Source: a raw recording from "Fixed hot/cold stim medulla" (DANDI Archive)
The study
Live larval zebrafish are imaged by two-photon microscopy while the water flowing past them is warmed and cooled, to ask how medulla neurons represent hot and cold.

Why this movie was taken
It is one of many optical planes recorded one after another, each during its own run of the same temperature sequence. Fish 89, 7 days post fertilisation, nac -/-; Elavl3-H2B:GCaMP6s; plane index 13, aimed at the medulla (hindbrain), possibly including neighbouring regions. The calcium indicator is in neuronal nuclei: each small spot is a nucleus, brighter when its neuron is active. One grey panel, 171 frames, 0-1068 s, each a 6.3 s average, so faster events are blurred; 0.893 µm per pixel, about 400 µm across. Fixed contrast, light smoothing, no motion or bleaching correction; speckle is photon noise and focus can drift. Orientation may be rotated or mirrored. Approximate temperatures (°C): 24.8 at start; 18.3 by 76 s; 25.7 at 101; 24.1 at 134; 31.3 at 158; 28.7 at 193; 34.5 at 220; about 32.5 for 247-318; 18 for 407-496; 25.3 for 539-624; 33.2 at 664; 32.3 at 739; 25.4 at 804; 24.1 at 866; about 18 for 917-969; 29.7 at 1005; 25.0 at 1050; 30.8 at end.

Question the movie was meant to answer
Does nuclear fluorescence of any neurons in this plane change with water temperature or its direction of change, and where and when?

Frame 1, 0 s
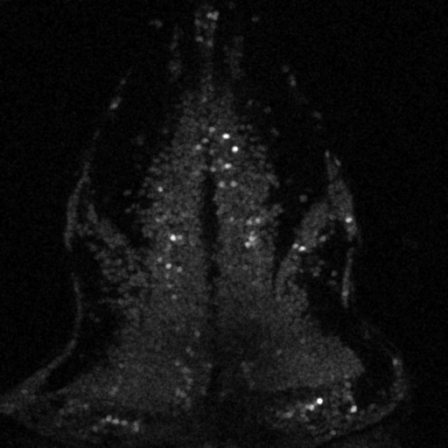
This is an optical section through the hindbrain of a living 7-day-old larva, with the medulla's two halves flanking a dark midline. The narrow end is probably caudal, toward the spinal cord, and the broad end rostral, toward the cerebellum. Smaller cell groups lie lateral to the main column; I cannot identify them from this plane alone.

In earlier larval zebrafish work, skin-innervating sensory neurons, notably trigeminal ones, carry temperature information into the hindbrain. There some neurons follow the temperature level and others its direction of change, and their output can shape swimming. When a neuron fires, calcium enters the cell and reaches the nucleus, where H2B:GCaMP6s brightens and then fades over seconds. The signal therefore reports slow or sustained firing better than single spikes. The experiment asks which of these neurons follow warming, cooling or neither.

At about 24.8 °C, before the first cooling, most nuclei sit at a dim, even baseline. A sparse minority is bright: a few beside the midline toward the narrow end, loose clusters in both halves of the mid-medulla, some in one lateral group, and short rows at the broad end. They may be tonically or spontaneously active, or simply rich in indicator. One frame cannot tie any of them to temperature.

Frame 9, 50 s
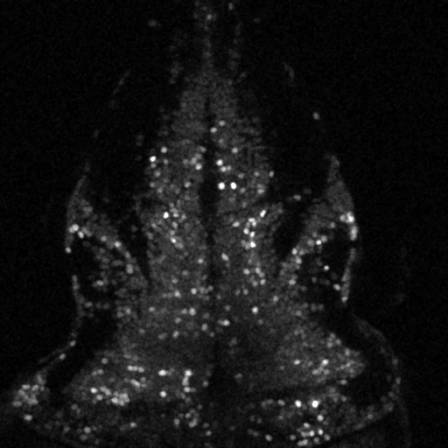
Many hindbrain neurons are joining in as the water cools toward its first trough, with calcium building up over tens of seconds. A few nuclei in the mid-medulla and at the broad end brighten by about 19 s. From 31 to 50 s they are joined by many more in both halves of the medulla, the lateral groups and, most densely, the broad end. Most, once bright, stay bright, which suggests sustained firing, although the slow nuclear indicator would also smooth out repeated bursts. The tissue nearest the spinal cord stays mostly dim, so this is not a uniform gain in signal.

Between 0 and 19 s the optical plane shifted, so early gains and losses, including the fading bright pair near the narrow end, may be different cells coming into view. The anatomy then holds steady, making the later recruitment more convincing as activity.

Cold-driven input could explain it, but so could arousal, swimming or the laser switching on. Rewarming by 101 s will test this: cold-driven cells should dim.

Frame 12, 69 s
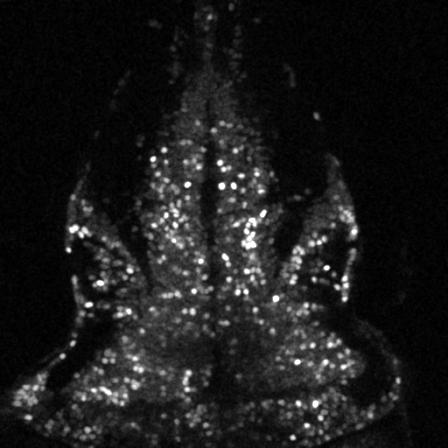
Cooling toward the trough now coincides with the broadest recruitment so far, in both halves of the medulla. Clusters already active at 50 s intensify through 57 and 63 s, including a chain of neurons in one half of the mid-medulla and one nucleus near the lateral edge that goes from dim to bright by 57 s. The largest step comes by 69 s, when many previously dim nuclei in the opposite half, the lateral groups and the broad end brighten together. Such near-synchrony suggests a shared input: probably strengthening cold drive, perhaps with a threshold near the trough, although a struggle or arousal would look similar.

The response is not uniform. A few nuclei at the broad end fade while neighbours brighten, and the most caudal medulla stays dim. Cold can itself brighten fluorophores and slow calcium clearance, which may add to the rise but would not readily explain these differences. A small focus change could account for some individual cells. Level and direction of cooling remain inseparable here.

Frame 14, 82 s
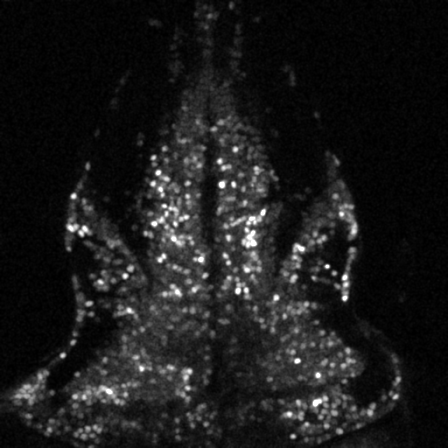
The hindbrain's activity is still growing as the water reaches its trough, then the pattern changes as rewarming begins. From 69 to 75 s the recruited nuclei stay bright and the overall signal rises again, by about two-thirds as much as in the step at 69 s. That step was therefore not a brief flash, and lingering calcium alone would not give a further rise, so firing probably continued to build toward 18 °C.

By 82 s, with the water only slightly warmer, many nuclei at the broad end and several beside the midline dim, while the chain in one half of the mid-medulla stays bright and other nuclei in the opposite half stand out more. The dimming cells could be driven by falling temperature and lose that drive at the reversal; the persistent chain could follow cold level, or simply retain calcium for longer.

However, faint nuclei and lone cells at the lateral edges also change between 75 and 82 s, suggesting a small focus shift that may have swapped cells in and out. The chain's persistence is therefore firmer evidence than the individual gains and losses.

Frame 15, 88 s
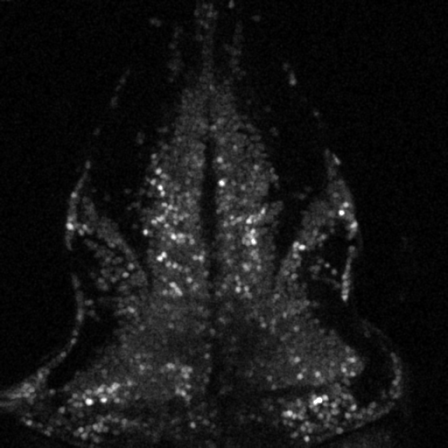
The hindbrain's cold-period activity is now subsiding quickly as the water rewarms, to roughly 22 °C if the change is steady. Neurons in both halves of the medulla, the lateral groups and the inner broad end dim together within one frame, suggesting that many lost drive at about the same time. This meets the prediction for cold-driven cells, although waning arousal would look similar. Warming slightly dims fluorophores too, but too little to explain this fall.

The decline is selective. One nucleus beside the midline stays bright, as do several in the opposite half and clusters at the broad end, where a few brighten, as does one cell near a lateral edge. The chain that persisted at 82 s is now fading but remains visible, so it lags its neighbours: slower calcium clearance or residual cold drive would both fit. Landmarks hold their positions, though a small focus shift could contribute. Cold level and cooling direction remain inseparable.

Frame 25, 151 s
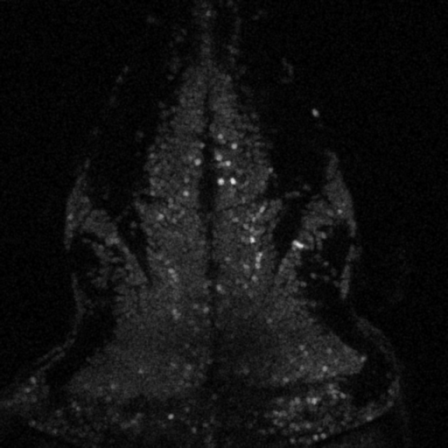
Most of the cold-period activity has ended by 101 s, with the water back near 25.7 °C: both medulla halves, the lateral groups and the broad end fall toward a sparse baseline and stay there. This supports cold- or cooling-driven firing, but arousal that has passed would look the same. A bright nucleus in one lateral group stays bright throughout, so its activity is not tied simply to cold.

The anatomy also shifts from 88 to 107 s, changes again by 119 s, then returns by 151 s to nearly its 107 s appearance. The dimming may therefore be partly a loss of cells from the plane, and the bright broad-end nuclei at 119-138 s, during slight cooling, may be other cells. Temperature itself may move the focus.

The similar planes at 107 and 151 s compare best: paired nuclei beside the midline are bright in both, while a chain in one half of the mid-medulla is slightly brighter at 151 s. Warming to roughly 29 °C has therefore recruited few neurons so far.

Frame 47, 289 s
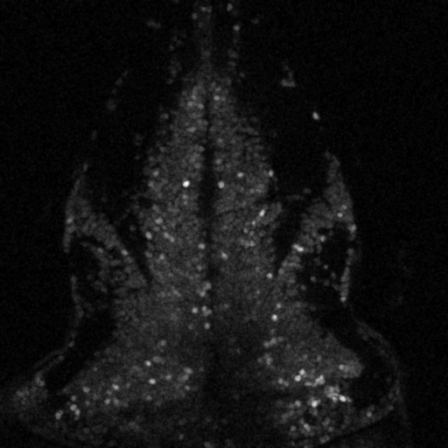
Sustained heat leaves the medulla mostly quiet while some rostral neurons stay active. Neurons at the broad end of one half are bright by 176 s and remain so through the slight cooling at 195 s; by 245-289 s, with water near 32.5 °C, clusters in both halves are active. Drive by warm level could explain this, but that first half is no brighter than it was near 24-25 °C at 119-138 s, so much of its activity may be independent of heat. The other half's broad end does gain, by roughly 40 per cent, although partly as the plane changes; slow calcium clearance or a lasting aroused state could also contribute.

The optical plane shifts strongly at 163-188 s, during warm water, and again from 213 to 239 s, so I cannot read the 34.5 °C peak cell by cell. From 245 to 289 s the anatomy is steadier, and small groups beside the midline and in a lateral row emerge gradually. Because temperature hardly changes, they may integrate warmth slowly or follow behaviour.

The lower part of the mid-medulla chain, visible at 151 and 195 s, is dim from 245 s, as is most of the paired midline group. Heat may suppress them, but a residual focus difference could hide them.

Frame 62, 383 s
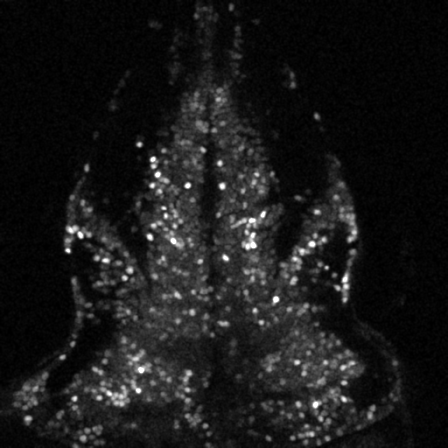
A second cooling is recruiting the hindbrain broadly again, so the first recruitment was probably not just a response to the laser switching on. While the water stays near 32.5 °C to about 318 s, one half's broad end dims by about a third, consistent with adaptation or waning arousal, but the other half's hardly changes. As cooling starts, the broad end brightens by 333-339 s, the mid-medulla chain rises above its hot level by 339 s and is bright by 352 s, and both medulla halves and the lateral groups build through 364 s, then strongly by 383 s. The most caudal medulla again responds weakly.

If the fall to 18 °C is steady, the chain is active at about 29 °C, well above the cold trough. That favours falling temperature, or cold relative to recent heat, over a fixed cold threshold; the later increase could still add cold-level drive or accumulated calcium.

The plane drifts slowly between 320 and 352 s, so the midline group's loss by 339 s is ambiguous. Landmarks match better from 364 to 383 s, making that rise more convincing. Startle or struggling remains possible; the 18 °C hold should separate cooling from cold.

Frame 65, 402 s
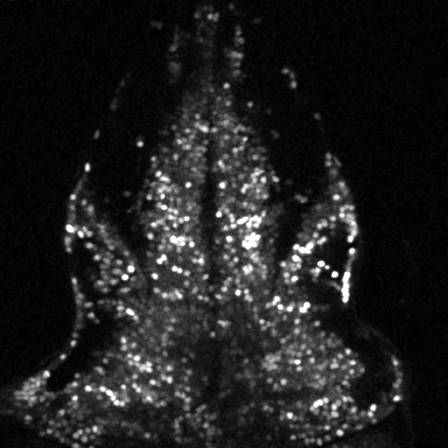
The hindbrain is making a second large jump in activity as the water nears its coldest, roughly 19-20 °C if cooling is steady. From 383 to 390 s little changes beyond a few cells in one lateral group; by 396 s that group, a nearby row of neurons at the rostral edge of the medulla and cells in both medulla halves brighten, and by 402 s many more medullary neurons join.

The step at 69 s came at a similar estimated temperature after cooling from only 25 °C, and it recruited a partly similar spread of cells. The repeat suggests that stronger cold adds neurons to those that joined earlier. It need not be a sharp threshold, because the gain from 376 to 383 s, near 22 °C, was about three-quarters as large as either step here. A struggle triggered by cold would also fit.

The lateral groups respond unequally. Some bright nuclei fade, including one near the midline and several at one half's outer edge, and caudal texture changes, so a focus shift or tilt has probably swapped some cells. The widespread rise in both halves is firmer than any single gain or loss.

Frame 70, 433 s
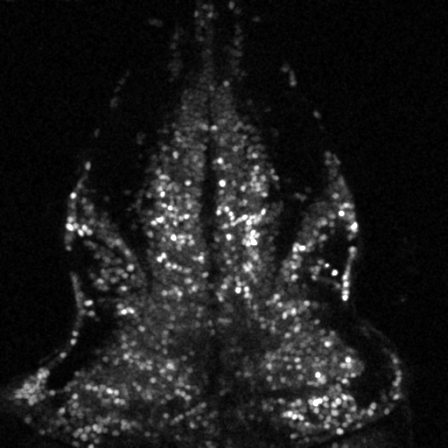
The hindbrain is passing from cooling into steady cold, and its populations are separating. With the water at about 18 °C from 407 s, broad activity holds level through 421 s; many neurons then fade gradually through 433 s, including the row at the rostral edge of the medulla, both lateral groups and much of one half's broad end. They may follow cooling, or respond to cold and adapt.

The mid-medulla chain and clusters in both halves remain bright some 26 s after cooling ended. The chain faded soon after the first rewarming began, so leftover calcium alone seems less likely here, although cold slows clearance. Continuing cold-level drive, perhaps added to the earlier cooling response, fits better. The fading weakens my idea that the late-recruited population simply follows cold level.

A compact group at the opposite broad end brightens from 421 s, but anatomy also changes there, and lone caudal cells fade. Slow focus drift probably contributes to both gains and losses.

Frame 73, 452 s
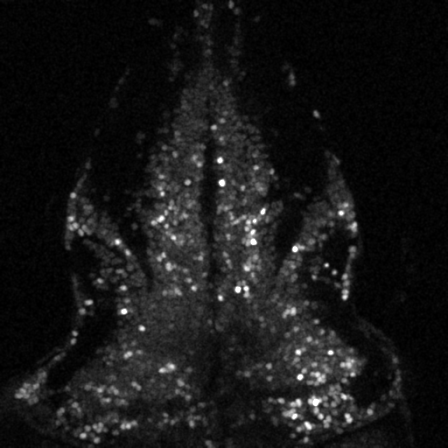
Much of the hindbrain is adapting to steady cold. At a constant 18 °C or so, neurons in both medulla halves, the lateral groups and one half's broad end fade progressively from 433 to 452 s. Even the mid-medulla chain is losing members, although its brightest nuclei persist about 45 s after cooling ended. This weakens my suggestion that the whole chain is held up by cold level: most of its cells may respond to cooling or adapt to cold, leaving a few with sustained drive. Slow calcium clearance in the cold, or waning arousal, could also give this gradual fall.

Two nuclei close to the midline and a pair near the medulla's rostral edge stay bright throughout, so they are better candidates for lasting cold drive, or may be tonically active.

The opposite broad end goes against the trend, with several neurons brightening toward its lateral side. Delayed cold input or behaviour could recruit them, but the changing texture nearby means slow focus drift may contribute.

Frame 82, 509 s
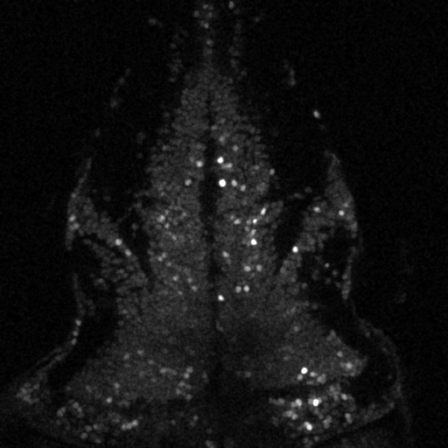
The hindbrain finishes adapting to steady cold, then begins to lose what remains as rewarming starts after 496 s. At a constant 18 °C or so, neurons in both medulla halves and the lateral groups keep fading through 490 s. Even the opposite broad end, which had gone against the trend, reverses from 465 s, so its gain was transient rather than lasting cold drive. A few of its cells persist, including one that brightens by 465 s and is still bright at 509 s.

The pair near the medulla's rostral edge outlasts most neighbours, then dims between 503 and 509 s, with the water probably near 20 °C. That fits cold-level drive, though the pair was already weakening slightly. Two nuclei beside the midline and the brightest chain members change little; full rewarming should show whether they are cold-held or tonically active.

Landmarks stay largely aligned, but a few medial nuclei emerge by 490-509 s, so slow focus drift may still swap cells.

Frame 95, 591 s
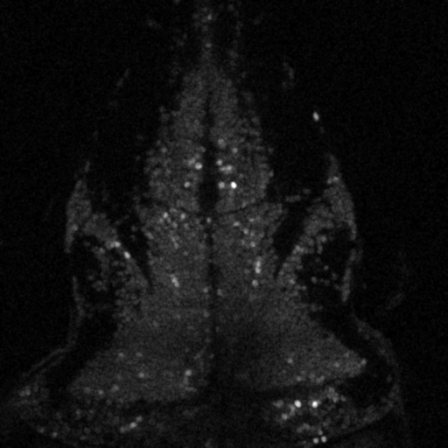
Rewarming ends the cold-period activity, and the hindbrain settles toward a sparse baseline at about 25 °C, broken by brief bursts. At 521 s, with the water probably near 22 °C, many medullary neurons are moderately bright for one frame, including some in the usually quiet caudal part. By 534 s most are dim and the mid-medulla chain is largely lost. At 547 s, with the water already steady, the inner margins of both lateral groups and cells in both medulla halves brighten together for one frame. This partly matches the 521 s spread, so a brief struggle or arousal is likelier than warming for both, although the plane shifts each time. The loss of the chain repeats the first rewarming and favours cold-dependent drive.

From 565 s landmarks are steadier. Caudal neurons flanking the midline remain active, much like the paired group at 107 and 151 s, so tonic firing near 25 °C seems likelier for this group than cold drive. A broad-end pair, bright at 565-578 s, is dim by 591 s, while a short mid-medulla column gradually brightens. With temperature constant, these changes probably reflect spontaneous or behaviour-related firing, or slow adaptation.

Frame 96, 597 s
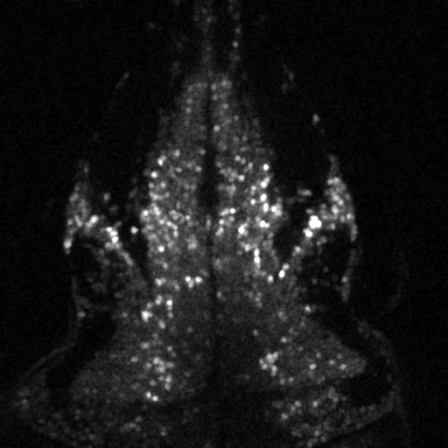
The hindbrain fires broadly with no change in water temperature: at a steady 25.3 °C or so, neurons in both medulla halves, both lateral groups and parts of the broad end become bright within one 6.3 s frame, raising total signal by about 40 per cent. The lateral edges of the medulla, the inner margins of the lateral groups and a longitudinal band in one broad end respond most strongly, while the caudal end again gains only scattered, weaker cells. Such abrupt, two-sided recruitment probably reflects a spontaneous struggle, swim bout or arousal, like a stronger version of the 547 s event, although no tail movement is recorded.

The plane also changes: the bright cells flanking the midline and two at the broad end disappear, and a transverse dark seam is lost. A struggle could cause both the shift and the firing. Newly exposed cells contribute, but the short mid-medulla column brightens in place, so activity rose too. If so, it should fade over tens of seconds.

The recruited set is not the cold one. Its spread differs from the gains at 69 and 402 s, when more of the broad end and the cells around the chain brightened, so those jumps were probably not this same event and cold drive remains the better explanation for them.

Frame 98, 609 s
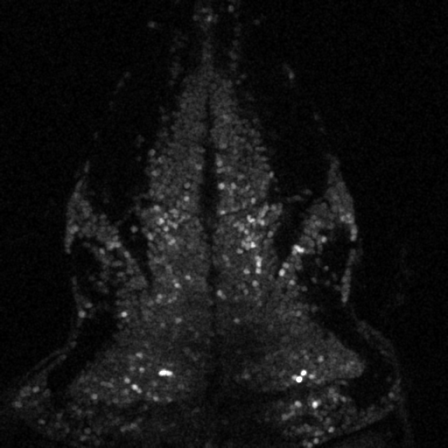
The hindbrain's broad activity is ending at a steady 25.3 °C or so, which again points away from temperature as its cause. At 603 s many neurons in both medulla halves are still bright, and the lateral groups and the medulla's lateral edges have weakened only slightly. By 609 s most of these cells are dim, and about a quarter of the added signal remains. The short mid-medulla column and a few cells at the inner tip of one lateral group can be followed nearly in place. They fade but remain visible, as expected when calcium clears after a brief bout of firing, probably during a struggle or arousal.

This steep fall with a weak remainder is close to the decay I predicted. The transverse seam also returns, so the plane has moved back at least partly, and cells leaving the plane may hasten the apparent loss. They cannot explain most of it: many cells bright at 603 s are dim in matching positions at 609 s, and earlier plane shifts at this temperature never raised the signal so much.

A few broad-end nuclei in each half are very bright at 609 s. One pair was already bright at 603 s; the pair in the other half may have fired late or just come into view.

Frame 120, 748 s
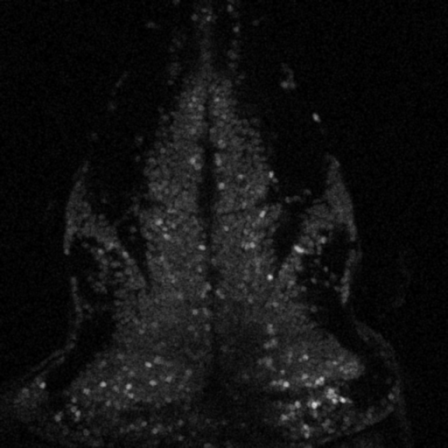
Reheating quiets the medulla again and leaves modest activity at the broad end. From 609 to 653 s the mid-medulla column fades, but this starts before much warming and may be calcium clearing after the 597 s event. The broad end also weakens as the water warms quickly. On the plateau near 33-32 °C some of its neurons return, a cluster in one half by 704-722 s and more in the other by 748 s. This loosely repeats the first heat plateau and could reflect warm level or slow integration of warmth, but the first half only regains about the level it had near 25 °C at 616-622 s, so heat tuning is weakly supported. The plane shifts strongly at 659 s, near the peak, and recovers gradually by about 690-710 s, so the onset of these responses is unclear.

A bright broad-end pair at 609 s dims, then a similarly placed pair is bright at 704-722 s; if these are the same cells, they are not purely heat-driven. One lateral-group nucleus is bright at 25 °C and on the plateau, suggesting tonic activity.

A short medial row at one broad end is visible by 729-735 s, still on the plateau and before cooling began at about 739 s, so it is not a cooling response; warm drive or drift could explain it.

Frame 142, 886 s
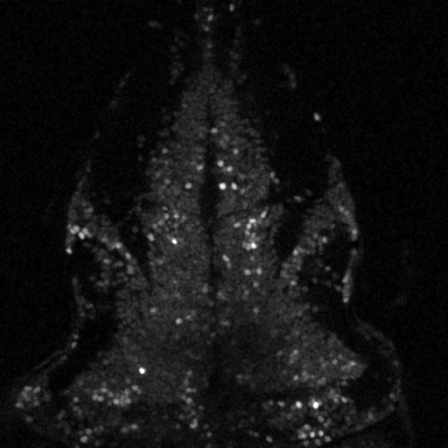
Two cooling episodes recruit the hindbrain twice, with a partial lull between them. As the water falls from about 32 °C, the mid-medulla chain brightens by 760-773 s, at roughly 29-30 °C. By 792-817 s, one broad end, cells in both medulla halves and a lateral group's edge are active. When cooling nearly stops, around 25-24 °C, that broad end falls to about a quarter of its peak by 842 s, then begins to rise again by 886 s, probably near 22 °C. Its activity follows the rate of fall, which favours cooling over a fixed cold level, though arousal could coincide.

The chain behaves differently. It dips by only about a fifth at 835-848 s, recovers by 854-866 s while the water is still almost steady, and then strengthens by 873-886 s, joined by more neurons beside the midline. At about 24 °C it stays roughly twice as bright as on the hot plateau, so level relative to recent heat, or slow adaptation, fits it better than pure cooling. One bright medullary nucleus opposite the chain also persists through the lull.

The plane shifts gradually between 773 and 792 s, so the first broad-end surge may include new cells, and landmarks change again by 886 s. The medial row seen at 748 s is lost by 792 s despite continued cooling, which fits drift or loss of warm drive.

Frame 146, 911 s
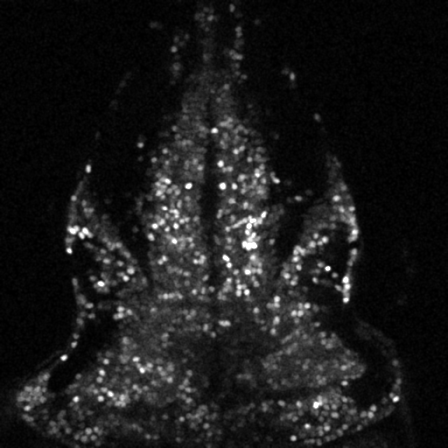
The hindbrain is being recruited in two stages as the water falls from roughly 22 °C to 19 °C. From 886 to 905 s activity builds gradually: the mid-medulla chain strengthens and extends along its half of the medulla, joined by a small arc of neurons beside the midline from 892 s and a short transverse row in the opposite half from 898 s. By 911 s neurons throughout both medulla halves, both lateral groups and much of the broad end brighten together, while the most caudal medulla again lags.

This is the third cooling whose steepest gain falls near 19-20 °C, and its spread resembles the gains at 69 and 402 s more than the burst at 597 s. Early neurons probably follow cooling or cold relative to recent heat, with others needing stronger cold. Because the temperature falls steadily, accumulating calcium or integrated cooling could also give this acceleration, so a sharp threshold is not shown. A struggle seems less likely, though a cold-triggered one is not excluded.

Nuclei flanking the midline and the chain stay in place, favouring real activity, though changing texture suggests slight focus drift. The bright nucleus opposite the chain weakens, so the gain is selective.

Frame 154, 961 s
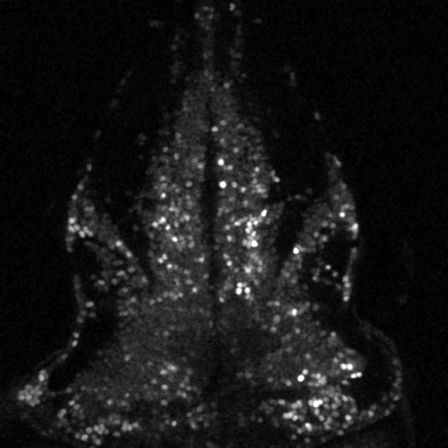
The hindbrain stays broadly active into the second 18 °C hold, then adapts. Overall activity is nearly level from 917 to 949 s: it dips slightly at 936 s, rebounds at 942-949 s with a few more caudal neurons joining, and only then falls quickly through 961 s, although the water stays near 18 °C. The rebound at constant temperature could be behaviour or arousal, with focus drift possible. Neurons in both medulla halves and both lateral groups share the later fall, while one half's broad end has faded steadily since 924 s. Such cells probably respond to cooling, or to cold and then adapt.

The mid-medulla chain thins but keeps its brightest members. Two nuclei beside the midline and a compact group at the medulla's rostral edge also stay bright about 44 s into the hold, probably under sustained cold drive or tonically active.

The opposite broad end again gains bright neurons, starting with a short lateral row by 923-930 s and extending by 961 s. A similar delay after the first hold began makes late cold recruitment likelier than the drift I emphasised at 433 s. Medullary landmarks hold well, but changing broad-end texture means a repeatable, temperature-linked focus shift remains possible.

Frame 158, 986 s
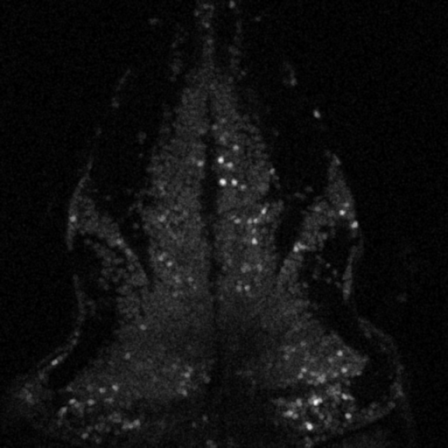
Rewarming is switching off most of the activity that survived the 18 °C hold. From 961 to 967 s, still in the cold, neurons fade only slowly, including the short lateral row in the late-recruited broad end, which suggests continued adaptation. Once warming starts after 969 s the loss accelerates: by 986 s, probably near 22 °C, both medulla halves and the lateral groups have largely dimmed. The compact group at the medulla's rostral edge holds through 974 s, then falls stepwise, and the chain shrinks to a few weak members. Their loss at the third rewarming favours sustained cold drive, with warming or faster calcium clearance hastening the decline.

The two nuclei beside the midline stay bright, so they are less temperature-dependent or slower than the chain; tonic firing is possible. The neighbour just lateral to one of them, again prominent, was also bright during the first cooling and in the third, at 886-924 s, so the moving plane explains its return better than recruitment by warming. Some broad-end clusters persist, but a bright pair there vanishes between 980 and 986 s, so a slight plane shift does contribute.

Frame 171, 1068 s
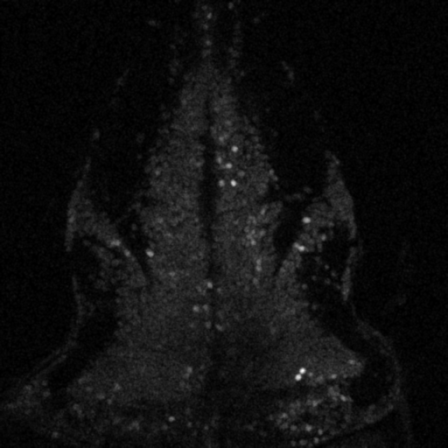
The hindbrain fires broadly during fast warming, at about 25-27 °C. Both medulla halves, the inner margins of the lateral groups and a longitudinal band at one broad end brighten at 993-999 s, and most are dim by 1005 s. These are the sites that fired at 597 s, at constant temperature, and differ from the population recruited by cooling, so a struggle or arousal, perhaps provoked by warming, is the likeliest cause. The hindbrain therefore shows two separable broad patterns, and this burst says little against cold drive of the other. Nuclei beside the midline also change position, so newly exposed cells contribute.

As water cools from 29.7 toward 25 °C, part of the mid-medulla chain brightens modestly by 1030 s, consistent with cooling rather than a fixed cold level. Broad-end neurons are recruited at 1030-1055 s, then mostly dim by 1068 s as water rewarms, apart from one bright pair; rapid warming may suppress them. A plane shift around 1037-1043 s limits cell matching.

The midline nuclei that were bright at 986 s are weaker here than a lateral neighbour, but the same reversal occurred at 547-640 s near 25 °C with the plane moved, so it does not settle whether they fire tonically.

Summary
Temperature input from skin-innervating neurons probably reaches the hindbrain here, as shown in earlier work. Firing lets calcium into nuclei, where the indicator brightens and fades over seconds. The medulla was sparse near 25 °C and was recruited most broadly by cooling: about 31-75 s, 333-421 s and 760-949 s, the last with a partial lull. The mid-medulla chain joined early in the second and third coolings, and recruitment accelerated until the water was near 18-20 °C. On both 18 °C holds, activity first held level (to about 421 and 949 s), then faded over tens of seconds, leaving a persistent minority that mostly dimmed on rewarming (82-107, 503-534 and 969-986 s). On the two heat plateaus the medulla was quiet while some neurons at the broad, probably rostral, end stayed active. Separate brief bursts at 547 and 597 s, at constant temperature, and at 993-999 s, during fast warming, lit a different set of sites, chiefly the lateral groups' inner margins and the medulla's lateral edges; struggling or arousal probably caused them. Focus shifts swapped some cells throughout.

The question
Partly. Populations in this plane change with temperature. Cooling recruits both medulla halves and the lateral groups, repeated three times here and seen in two other planes of this fish and in a second fish. The mid-medulla chain is active by about 29-30 °C during cooling (339, 760-773 s), dips only slightly when cooling slows (835-848 s), and keeps its brightest members on the cold holds (452, 961 s). It fits cold relative to recent heat, with partial adaptation, better than falling temperature alone. One broad end follows the rate of cooling more closely (792-842 s). Warm-level tuning at the broad end is weakly supported: one half is no brighter on the plateaus than near 25 °C. No population clearly follows warming alone. Single-cell tuning is not settled: focus shifts often accompany temperature change, both heat peaks were unreadable, and swimming was not recorded.

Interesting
1. Two broad patterns are separable. The cold gains (69, 402, 911 s) resemble each other in space, and the bursts (547, 597, 999 s) resemble each other, but the two sets overlap little; two other planes of this fish also show distinct bursts. This suggests a cold-driven population and a separate motor or arousal population. Confidence is moderate to high that the patterns differ, moderate for a motor cause. Tail recording, then repeating the sequence under paralysis, would test it.

2. One half's broad end keeps and adds bright neurons after cooling stops (from 421 and 923-930 s), while the medulla fades. It may integrate cold or escape inhibition. The repeat gives moderate confidence, but temperature-linked focus drift remains possible. Longer holds with a structural reference marker, in several fish, would test delay and sidedness.

3. Cooling has a history effect in the mid-medulla chain: near 24-25 °C it is brighter after cooling from heat (816-866 s) than after warming from cold (540-565 s). This could be slow adaptation to recent temperature. Confidence is low to moderate because the plane differs. Approaching one temperature from above and below, with focus correction, would test it.

